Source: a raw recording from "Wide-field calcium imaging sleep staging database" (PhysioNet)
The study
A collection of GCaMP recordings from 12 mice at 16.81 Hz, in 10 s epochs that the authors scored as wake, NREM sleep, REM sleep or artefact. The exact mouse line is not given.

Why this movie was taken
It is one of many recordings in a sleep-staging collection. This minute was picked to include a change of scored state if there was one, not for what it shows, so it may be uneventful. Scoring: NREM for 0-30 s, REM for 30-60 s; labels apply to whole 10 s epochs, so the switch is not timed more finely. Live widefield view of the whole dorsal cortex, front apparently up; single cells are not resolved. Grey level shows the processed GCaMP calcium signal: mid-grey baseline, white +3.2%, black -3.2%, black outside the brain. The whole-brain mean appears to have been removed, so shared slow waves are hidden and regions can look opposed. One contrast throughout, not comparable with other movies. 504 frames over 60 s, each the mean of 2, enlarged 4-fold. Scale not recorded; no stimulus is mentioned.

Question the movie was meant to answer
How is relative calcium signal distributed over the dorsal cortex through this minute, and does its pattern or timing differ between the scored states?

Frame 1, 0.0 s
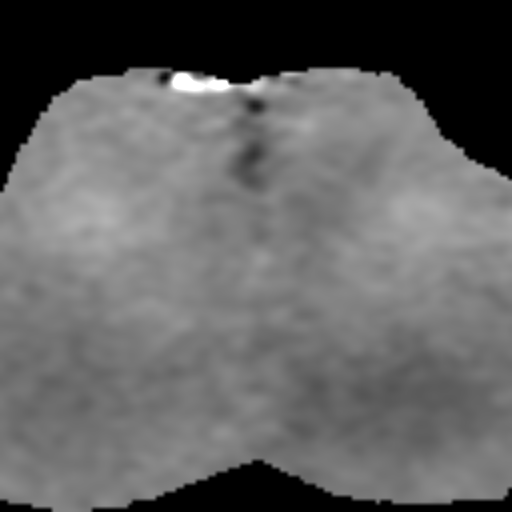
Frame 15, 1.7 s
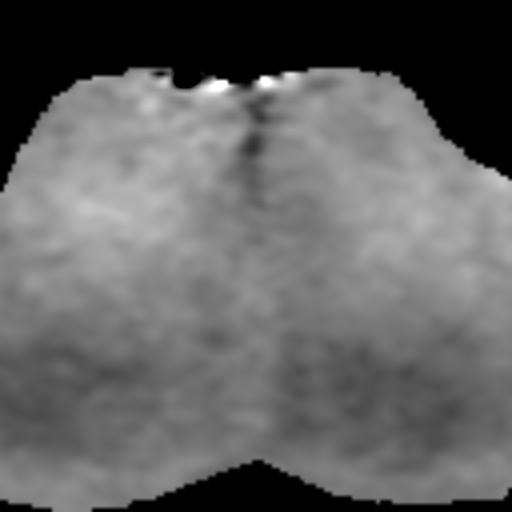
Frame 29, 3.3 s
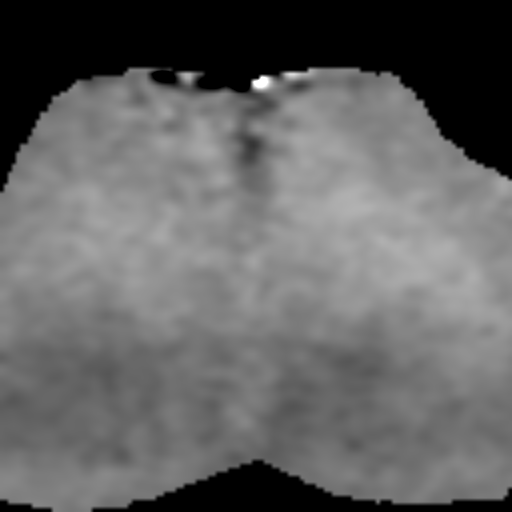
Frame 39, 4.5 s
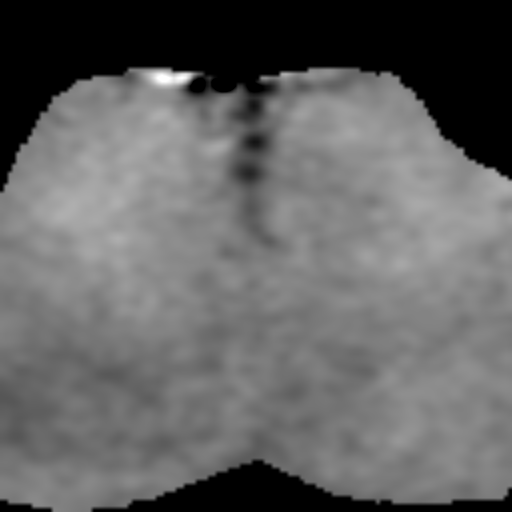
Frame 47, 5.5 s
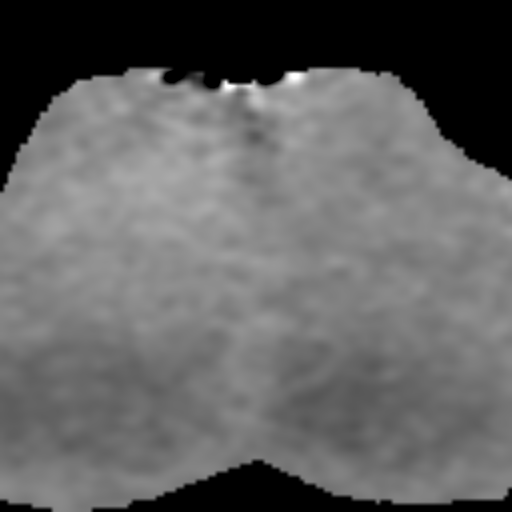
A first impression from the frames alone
The relatively quiet territory appears to step from back to front twice, and the posterior areas re-ignite about 27 s apart. Seen: visual cortex is the main low territory until about 22 s, central-lateral cortex is low at 25-34 s, and frontal and anterior-lateral cortex are low at about 38-42 s. The order then repeats faster: medial posterior cortex is low at 44 s, central-medial cortex at about 47-53 s, and anterior-lateral cortex from 54.9 s to the end. The two posterior rises begin near 27 s and 54.6 s, one in scored NREM and one in scored REM. Established: slow, spatially ordered fluctuations over seconds to tens of seconds occur in rodent cortex and can accompany neuromodulatory changes. Inference: one infraslow sequence may run across the scored boundary, so the apparent REM pattern could partly be a phase of that cycle. The notes describe these as separate state-linked phases. Two passes read by eye, with the whole-brain mean removed, cannot establish travel or a period, and the frontal rise at 42.7 s and the low band returning toward centre at 47-53 s do not form a smooth front.

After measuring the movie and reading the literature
No proven 27-second cycle entering REM sleep
As this mouse passes from non-REM into REM sleep, the relatively quiet part of its cortex does shift from back to front in two rough passes, but tests do not establish a travelling or repeating 27-second cycle, and the minute ends in a back-high, front-low pattern much like the one already described for REM sleep.

In this minute a mouse goes from scored NREM into scored REM. The first reader saw the relatively quiet territory move from back to front twice, with two posterior rises about 27 s apart, and suggested one infraslow sequence crossing the state boundary.

What the claim most needs cannot be run: the unsubtracted signal, EEG, EMG and long recordings are not available, and two passes cannot give a period. Of the tests that can be run, most came out against it.

The maps and rough order are real. Visual cortex is low first, then somatosensory, then, after a return to posterior midline, frontal and anterior-lateral cortex. Trough times are ordered in both passes, more than in surrogates (p about 0.01), but that test was post hoc. A similar order appears in 1 of 5 other movies.

Travel is not shown. The flux measure gives p = 0.58, while it finds a planted 27 s sequence; in the real data it would miss a planted wave of 0.3%. The two posterior rises have different maps (r = 0.17) and change maps (r = 0.25); at the second, 9 of 11 regions step within about 0.5 s.

The last map, at 55.5-60 s, correlates 0.94 with a scored-REM map of the same mouse in another recording. Outside that recording, r exceeds 0.5 in 10 of 18 REM, 5 of 24 NREM and 0 of 18 wake windows. The link to scored state is loose: Ms6_fc4 is REM-like through scored NREM, Ms8_fc5 keeps the map for 20 s after its REM label ends, and 4 of 6 scored-REM windows here are below 0.5. I first described four held states with jumps; surrogates produce changes as abrupt (p = 0.14), so I withdraw that.

The nearest paper opened, PMC9653484, reports an occipital/retrosplenial map that dominates REM intermittently, appears in NREM and increases in the 20 s before REM. That covers most of what is seen. What is left is a rough order in one or two movies.

Processing could have produced part of it. The brain mean is flat, so each rise forces a fall elsewhere, and a 'low' may not be quiet. The minute was selected to hold a state change, and the last map is cut off by the end of the excerpt. Blood-volume residue is untested.

Conclusion: the order by eye is partly confirmed, the infraslow-cycle reading is not supported though a weak wave is not excluded, and the movie is best described (about 60%) as irregular shifts ending in a known REM-type map. Cause and mechanism are untested.

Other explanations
1. Infraslow travelling sequence crossing the boundary (first reader). For: trough order in both passes; weak posterior-leading flux of the same sign in 3 of 3 NREM-to-REM movies (one-sided p 0.32, 0.05, 0.05). Against: flux not significant here, dissimilar rises, near-simultaneous last switch in 9 of 11 ROIs. A wave at or below about 0.3% is not excluded. About 12%.

2. NREM alternation of REM-like and opponent maps, linked to infraslow sigma power, followed by REM. For: published in mice (PMC9653484); 0-5 s is an opponent map (r = -0.62); Ms6_fc4 shows a REM-like map in NREM. Against: no EEG; 30 s cannot show a period; first rise r = 0.18. This can coexist with the best explanation; as the main account about 15%.

3. Mean removal as sole source. For: the mean is flat, so opposition is forced and a 'low' need not be quiet. Against: it does not select bilateral maps that match across recordings. About 5% as sole cause; it certainly shapes the signs.

4. Blood-volume residue. For: large sleep-related blood-volume changes in mice (PMC7758068). Against: nothing measured here; correction method unknown. Cannot be tested; about 8%.

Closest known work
PMC9653484 (Nat Commun 2022; opened) is nearest. Same: mouse dorsal-cortex calcium imaging with global signal removed; occipital/retrosplenial-high map dominates REM but is transient; REM-like and somatomotor-high opponent maps alternate in NREM; REM-like states increase in the 20 s before REM; activity often spreads from RSP. Captions of Figs 4c, 5c and 6a suggest these are plotted. Left as new: only a rough double back-to-front order of lows in 1 movie (similar in 1 of 5 others), and about 12 s without the REM map inside scored REM, which their intermittent REM pattern already allows. Only passages were read.
PMC7758068 (eLife 2020; opened, passages): blood-volume changes in mouse sleep; a confound, not a match.
PMC4737658 (not opened, abstract): infra-slow propagation in human fMRI reorganises between wake and slow wave sleep; other species and signal.
PMC13270127 (not opened, abstract): brainstem infraslow component before NREM-to-REM transitions; not cortex.
PMC5298853 (not opened, abstract): 0.02 Hz (about 50 s) spindle-band oscillation in NREM; not a map sequence.

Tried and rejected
- My first version claimed jumps between four held patterns. The step test did not support it here (p = 0.14 and 0.49; 0-54 s p = 0.46 and 0.62), although step statistics were significant in Ms8_fc5, Ms12_fc3 and Ms10_fc7 and on one measure in Ms12_fc10. Claim withdrawn.
- My first version called the 40 s held map in Ms8_fc5 REM; only 0-20 s is scored REM. Corrected.
- Lag cross-correlation with the most posterior band: lags ran to the +/-12 s limit, slopes no larger than surrogates (p 0.88, 0.59); uninformative. Replaced by flux with a planted control.
- Centroid of the lowest 20% of pixels: forward twice, but irregular, with early right-hemisphere jumps at 12-18 s.
- 0.5-4 Hz residual power as a marker of REM onset: gradual decline with a late rise; shared slow waves are removed.

